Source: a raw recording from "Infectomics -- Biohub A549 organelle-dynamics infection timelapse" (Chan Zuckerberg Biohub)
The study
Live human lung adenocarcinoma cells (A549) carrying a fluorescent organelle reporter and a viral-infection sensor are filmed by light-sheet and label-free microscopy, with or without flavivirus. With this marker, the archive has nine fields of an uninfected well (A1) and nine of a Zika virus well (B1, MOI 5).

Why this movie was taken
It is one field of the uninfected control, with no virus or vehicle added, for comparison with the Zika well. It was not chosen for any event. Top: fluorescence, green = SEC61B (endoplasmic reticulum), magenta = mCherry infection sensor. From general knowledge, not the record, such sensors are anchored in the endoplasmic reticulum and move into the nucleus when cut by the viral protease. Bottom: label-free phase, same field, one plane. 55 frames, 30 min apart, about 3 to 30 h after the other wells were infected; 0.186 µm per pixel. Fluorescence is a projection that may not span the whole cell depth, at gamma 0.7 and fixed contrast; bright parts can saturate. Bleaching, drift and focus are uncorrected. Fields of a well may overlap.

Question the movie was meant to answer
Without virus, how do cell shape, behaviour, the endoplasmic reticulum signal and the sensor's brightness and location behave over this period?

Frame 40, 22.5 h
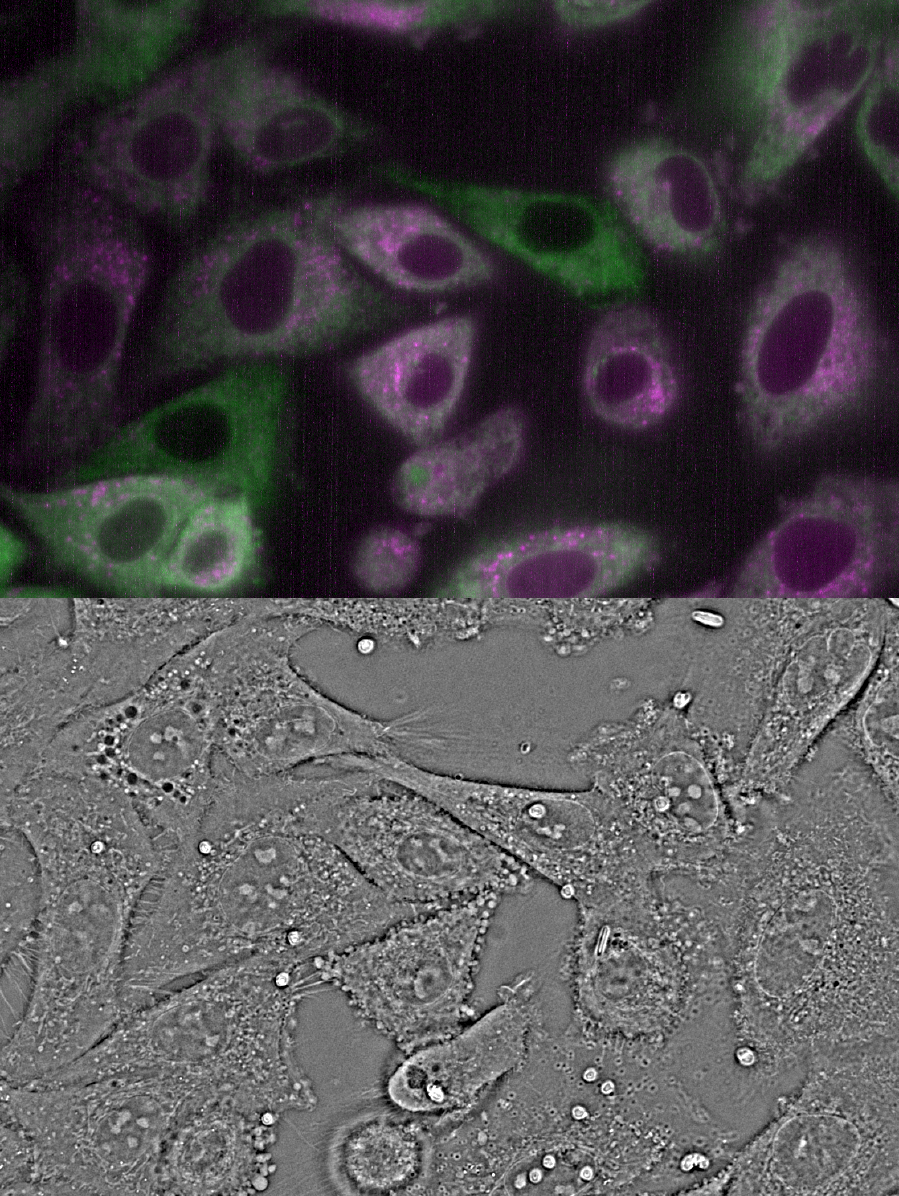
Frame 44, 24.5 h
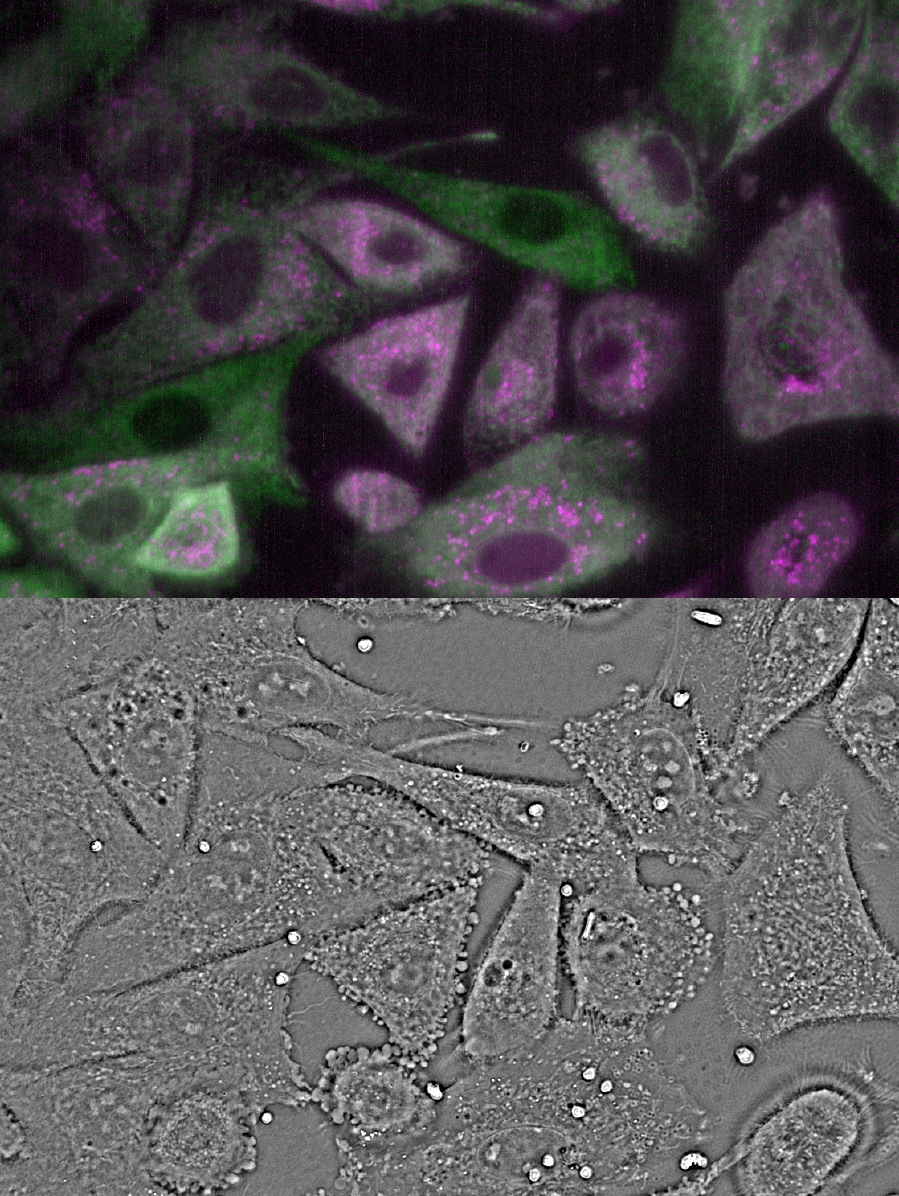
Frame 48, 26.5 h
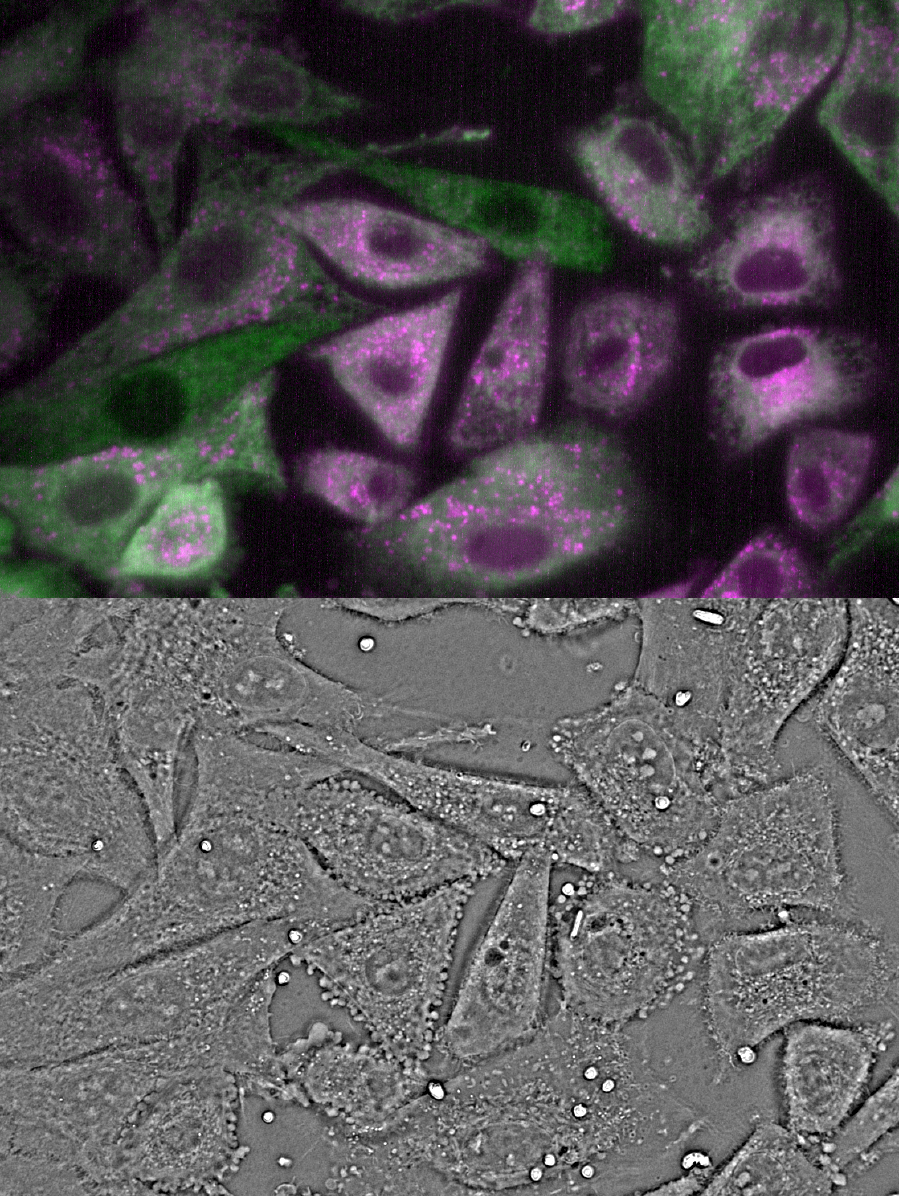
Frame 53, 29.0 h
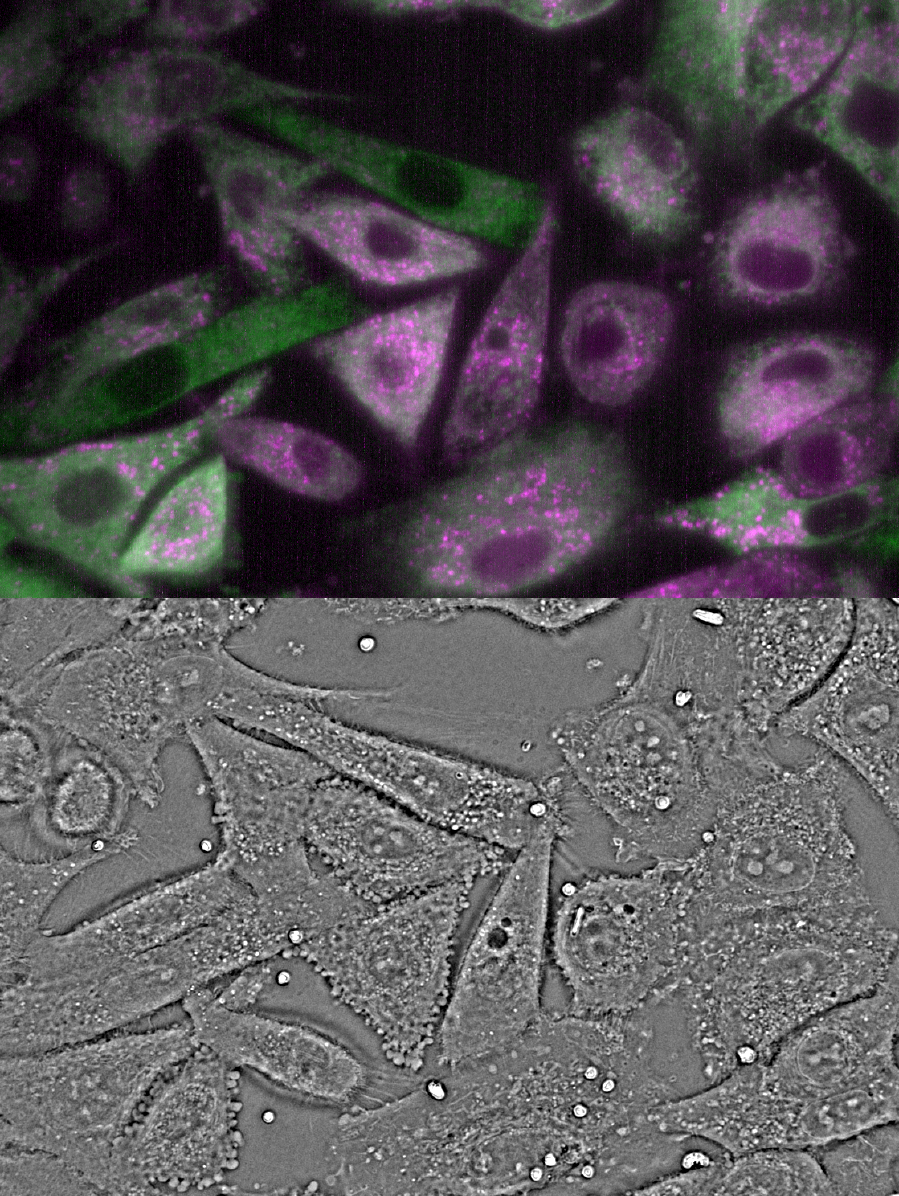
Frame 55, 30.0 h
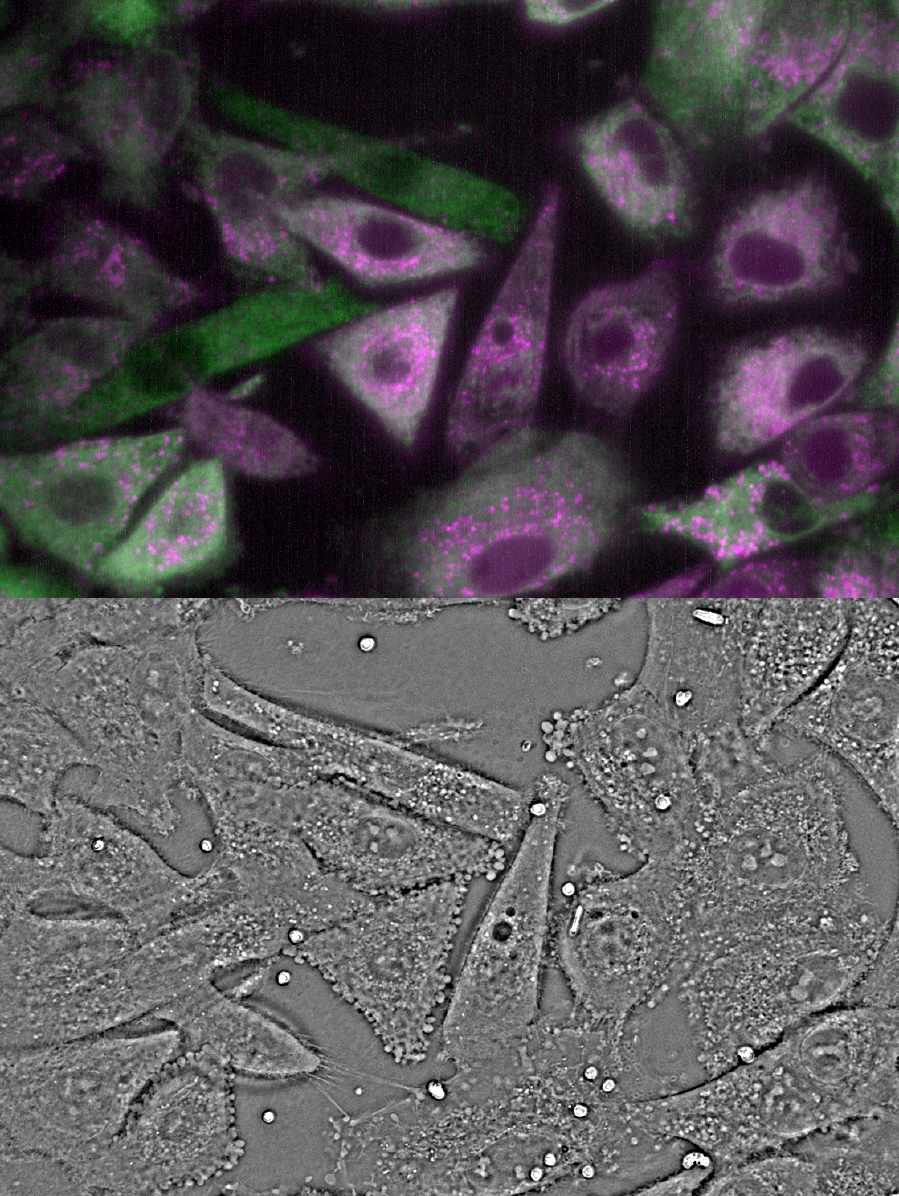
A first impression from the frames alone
A strikingly unequal division: one product inherits the large vacuole and never shows a clear nucleus. Seen: a small sphere and a larger elongated body appear at 22.5 h. The sphere respreads, gains a nucleus-like gap and crawls. The vacuole-bearing product spreads and survives to 30.0 h, but its only clear dark gap is the vacuole. Inference: it could be an anucleate cytoplast, a product of faulty chromosome segregation with the vacuole in the way, or a cell whose nucleus is hidden by overlying ER and puncta. A living anucleate product in a control would be notable.

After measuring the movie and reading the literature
Unequal-looking division, one daughter's nucleus never seen
In one division of an uninfected lung cancer cell, the daughter that kept a large dark inclusion never showed a clear nucleus in this view for 7.5 hours; its nucleus may well be hidden rather than missing, but without a DNA label or the full depth this movie cannot tell.

This movie has no DNA label, z-stack or virtual nuclear stain, so it cannot test whether a nucleus is missing. The case is one division.

Between 21.5 and 22.5 h a spindle-shaped control cell carrying a dark inclusion divides. It first has an ordinary nucleus with nucleoli. The nucleus breaks down at frame 38, a chromosome gap is seen in the rounded body at 39, and two products are present at 40: a sphere, and an elongated body holding the inclusion.

The early inequality is real in projection. The inclusion daughter covers three times its sister's area at frames 41-42, while two other divisions gave 0.90-0.98 soon after division, so this is 1 of 3. It shrinks: area ratio 1.9 at frame 44 and 1.3 at 52, endoplasmic reticulum signal 3.3 to 1.24. I infer delayed respreading of a round sister that a projection under-counts. Growth or focus could contribute, volumes were not measured, and the other pairs were not measured late.

The nuclear observation is sounder. Of six daughters from three divisions seen enlarged, five showed a clear nuclear gap. The inclusion daughter did not, at frames 40-55. Its darkest nucleus-sized patch stays at 0.49-0.64 of the cell median at the five frames scored, against 0.22 for its sister at frame 50 and 0.06 for the mother, and lies in a dim, ER-poor part of the cell.

A nucleus can be hidden: a daughter of the 17 h division had a gap at frame 30, lost it by 33 under ER and puncta, and regained it at 37. That is 1 of the other 5, for about 2 h, so it supports hiding in principle but not for 7.5 h.

In phase an arc-bounded granular oval lies beside the inclusion at frames 46-49, with a smooth sensor zone nearby. Measurements against reading it as a nucleus: ER is not excluded (in/out 0.92-1.03; sister 0.39), puncta are fewer inside at 49 but not at 53-54, the ratio map shows nothing distinct, and no nucleolus is resolved.

The projection could have produced this by adding ER above or below the nucleus, or missing the nucleus's depth. Whole-field defocus could not, since neighbours show nuclei in the same frames.

I put a present but unseen or irregular nucleus at 0.65, an anucleate product at 0.12, and leave the rest undecided. Whether the inclusion mattered is untested. Four other control movies, sampled by eye, showed no similar case, and the record reports none. The nearest paper opened reports unequal HeLa daughters from off-centre plates. The archive's 3D phase volume would be the next test.

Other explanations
Probabilities for the nucleus question: nucleus present 0.65 (above), anucleate 0.12, undecided 0.23.
(1) Anucleate cytoplast, all chromatin in the small sister: 0.12. For: no clear gap at frames 40-55; 5 of 5 other daughters show one; candidate oval contains ER. Against: phase oval at 46-49; the chromosome gap at 39 looks central in the rounded body (by eye). Not excluded.
(2) Missegregation or multi-lobed nucleus: 0.2, included in the 0.65. For: several small dark ER patches at 50-55. Against: no bridge or laggard seen, but a 30-min interval without a DNA label would miss them.
(3) Projection or focus artefact: part of the hidden-nucleus explanation. Neighbours and sister show nuclei at 48-52 in the same frames, so whole-field focus is not the cause; the triangle cell's contrast weakens at 53-55.
(4) Separate question, cause of inequality: the inclusion displaced the spindle, about 0.1. It went whole to the larger product, but n = 1 and nothing tests cause.

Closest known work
Nearest opened: PMC4536468 (passages; Tan et al. eLife 2015). In HeLa, daughters' volumes never differed by more than 20% in wild-type cells; an off-centre metaphase plate gave unequal daughters; it cites Kiyomitsu and Cheeseman 2013 for off-centre spindles. Same: unequal daughters in a human cell line, sized in phase. Different: induced, with spindle and kinetochore markers, no inclusion. Our ratios are projected area and fluorescence, not volume, so not comparable to their limit. What is left as new: only an unexplained single case of a daughter with an inclusion and no visible nucleus.
PMC10858565 (opened, passages): tumour cells shedding parts, in one case with nuclear material; not a mitotic anucleate daughter.
PMC9816111 (abstract only): engulfed cells inside dividing cells, with lengthened mitosis and abnormal cytokinesis; here the inclusion's nature is unknown.
PMC9957731 (abstract only): asymmetric mitosis in polyploid giant cancer cells.

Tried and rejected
Sensor/ER ratio map: clear in mother, triangle daughter and sister; puncta dominate in the inclusion daughter and no nucleus-like patch stands out, which counts against a plainly visible nucleus. Automatic watershed merged neighbours at 40, 44, 48, 50 for this pair and failed at 30, 31, 33 for the triangle pair; discarded, and 44-52 redone with hand polygons. Puncta exclusion held at 49, partly at 55, not at 53-54. Darkest-patch minima in the inclusion daughter fell in the dim lower part of the cell, so the score shows no deep gap but does not locate a nucleus. Frame 34 is out of focus and was not measured.

